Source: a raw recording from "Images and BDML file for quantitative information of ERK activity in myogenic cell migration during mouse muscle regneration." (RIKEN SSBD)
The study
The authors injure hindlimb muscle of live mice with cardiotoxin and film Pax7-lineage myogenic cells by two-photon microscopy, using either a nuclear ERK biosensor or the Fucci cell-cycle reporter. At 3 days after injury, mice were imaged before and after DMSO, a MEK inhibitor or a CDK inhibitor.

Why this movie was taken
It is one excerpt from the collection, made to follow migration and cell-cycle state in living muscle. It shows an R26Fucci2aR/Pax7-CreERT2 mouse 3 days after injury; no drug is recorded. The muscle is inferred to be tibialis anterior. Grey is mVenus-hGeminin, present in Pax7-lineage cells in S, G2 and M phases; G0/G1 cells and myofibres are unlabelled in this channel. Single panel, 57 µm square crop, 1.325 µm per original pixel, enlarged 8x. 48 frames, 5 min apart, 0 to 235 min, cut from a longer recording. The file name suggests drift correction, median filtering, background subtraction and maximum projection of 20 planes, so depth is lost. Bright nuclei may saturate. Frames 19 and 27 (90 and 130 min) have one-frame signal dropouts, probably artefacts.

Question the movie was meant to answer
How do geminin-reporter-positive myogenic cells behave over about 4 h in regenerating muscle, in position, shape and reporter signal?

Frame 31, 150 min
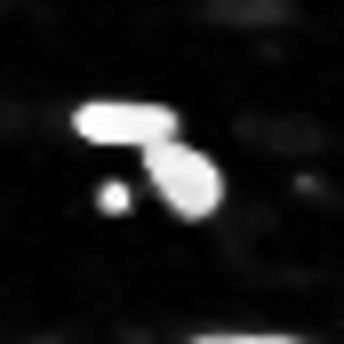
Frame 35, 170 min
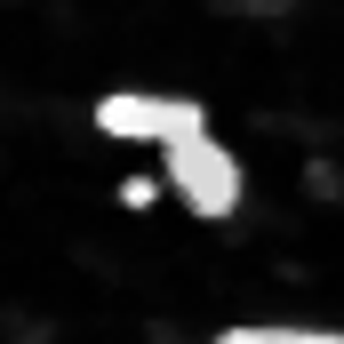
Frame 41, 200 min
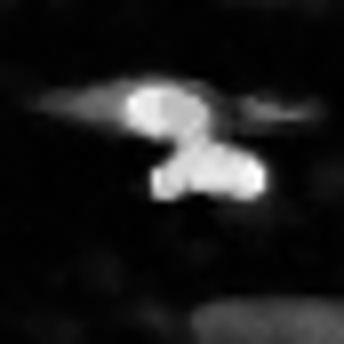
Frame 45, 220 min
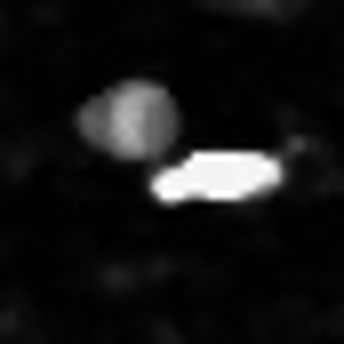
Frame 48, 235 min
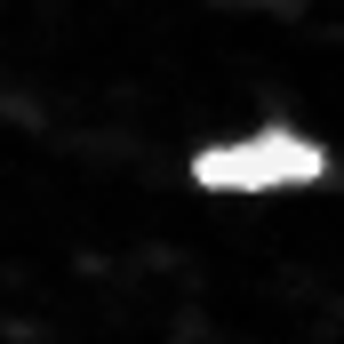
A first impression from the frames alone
The leader restarts only after its outlying lobe is drawn back in. Seen: after about two hours as a separate sphere, the small body becomes bridged to the leader at 180 min. The bridge widens through 185-210 min, the lobe forms the rear end of an elongated nucleus by 220 min, and fast forward movement follows at 220-235 min. The leader swings back onto the tissue axis as the bridge thickens, so the lobe ends up directly behind it. Inference: retrieving a snagged lobe could be the rate-limiting step that releases the cell, making the nucleus an anchor as well as an obstacle. The order is visible but comes from one cell, and the 180 min frame also shows other intensity changes, so a depth shift could have helped reveal the bridge.

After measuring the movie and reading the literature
Muscle progenitor speeds up after regaining nuclear lobe
In one migrating muscle-forming cell in injured mouse muscle, a small piece that had separated from the nucleus in the image rejoined it 10 to 25 minutes before the cell moved fast again, but the neighbour overlapping it was dividing at the same time, so the cause of the restart is unknown.

What cannot be tested comes first. This is one restart in one cell, in a projected, filtered excerpt, with no depth, envelope label, perturbation or second movie. The order of events can be checked; what released the cell cannot.

The order holds. A small round body trails the leading geminin-positive nucleus, looks separate for about two and a half hours, is bridged again at 180-195 min, and forms one elongated nucleus with it by 220 min, with roughly additive area. Fast movement follows at 205-235 min, ending at about 22-31 um/h depending on the background used for registration.

The body is most likely part of the leader's nucleus. Its first bridge, at 15-20 min, is stronger to the leader than to the follower, and at 70-175 min its steps match the leader's (r 0.85, 17 steps) but not the follower's (r 0.20). Against this, no connection is visible at 25-50 min, and at 40-60 min the body lies nearer the follower.

Tracking adds an earlier chapter. The leader first ran ahead about 18 um while the lobe lagged, reaching 21 um apart. The distance then shrank to about 12 um within 15 min, the lobe moving forward and the leader starting a slide back of about 7-8 um by 95 min. This survives measurement against the bottom nucleus. Recoil of a stretched connection fits, but is inferred; stepwise coupling in that interval is not shown (four steps).

Several measurements speak against lobe retrieval as the release. The early fast run happened despite separation. The lobe moved with the leader during the stall, so it was no fixed anchor. The leader stalled again at 180-200 min although already bridged. The bridge did not grow evenly, weakening at 155-160 min. The follower, overlapping the leader since about 115 min, also entered mitosis at about 200 min and divided by 225 min, its junction fading as the leader sped up. Rejoining, repolarisation and loss of contact cannot be separated.

Could the projection have made the bridge? Partly possible: focus shifts at 180 min and the bottom nucleus stays dim afterwards. But the join strengthens after a small landmark recovers and lasts to the end.

The nearest opened paper, PMC6627020, reports speed peaks on nuclear recoil in cultured tumour cells; PMC9376816 reports entangled lamin-null nuclei. What remains is a single in vivo example in a muscle progenitor. The probable source paper could not be read.

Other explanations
1. Spontaneous run, reversal and repolarisation, with reunion a consequence of the cell regaining its axis (about 35%). For: whole-nucleus reversal at 60-95 min; alternating movement and pauses in these cells in vivo (PMC12917047). Against: nothing decisive.

2. Release from the neighbour (about 25%). The follower's overlap begins by 115 min (saddle 49 to 238). It then divides: reporter spills through the cell at 200 min, rounding 210-215, plate-like band 220, two dim daughters 225, signal gone 230-235; saddle to the leader falls from 217 (195 min) to 45 (220) and 30 (225). For: as well timed as rejoining. Against: the stall began before overlap; part of the saddle fall is loss of reporter by degradation; overlap in projection is not proof of contact.

3. Other causes not visible in this channel, such as matrix opening or an unlabelled cell (the remaining about 15%). Untestable here.

The next two concern what the body is, not why the cell restarted.
4. Bridge is only projection overlap or a depth change (about 10%). For: focus shift at 180 min, lasting dimming of the bottom nucleus, 1.325 um pixels, median filter. Against: rise continues to 195 min, lobe stays with the nucleus to 235 min, area additive.
5. Debris, micronucleus, or a lobe of the follower (about 10%). For: nearer the follower at 40-60 min. Against: early bridge, co-movement with the leader and final union with it.

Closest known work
Nearest opened: PMC6627020 (passages). HT1080 Fucci cells in collagen and microdevices. Same: nuclear deformation slows migration; rear release and recoil give a speed peak; authors ask whether this occurs in tissue repair. Differs: tumour cells in vitro, pores, no separated lobe rejoining; S/G2 nuclei oscillate less, whereas this cell is geminin-positive. Left as new: one in vivo muscle progenitor with separation, pull-back and rejoining before fast movement.

PMC9376816 (passages opened): lamin-null nuclei entangle on posts and stop, normal nuclei pass. Differs: in vitro, no release by reabsorption in passages read.

PMC12867410 (passages opened): review of nuclei in confined migration; no snagged lobe in passages read.

PMC12917047 (passages opened): muscle stem cells in vivo 3 days after cardiotoxin, movement and pause phases, division. Membrane label in the intravital part; no nuclear lobe in passages read.

PMC10309577: abstract only, neutrophil nuclear segmentation and migration.

PMC7714504, PMC10584350, PMC4744135: tried, not open.

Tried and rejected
Dim right-hand spot as landmark: it moves against background and the bottom nucleus; discarded. Coarse consecutive registration replaced by a multi-lag solution. One-frame focus jump as the whole explanation of the bridge: rejected. Lobe separation always stops the cell: rejected. Lobe belonging to the follower: not favoured by co-movement and early bridge, though nearer at 40-60 min. Creep before bridging: withdrawn, reference-dependent. Upper/lower background check of the late run: direction holds, speed loosened to about 22-31 um/h. Frames 19 and 27 excluded. Not runnable: other cells, envelope label, depth, perturbation.

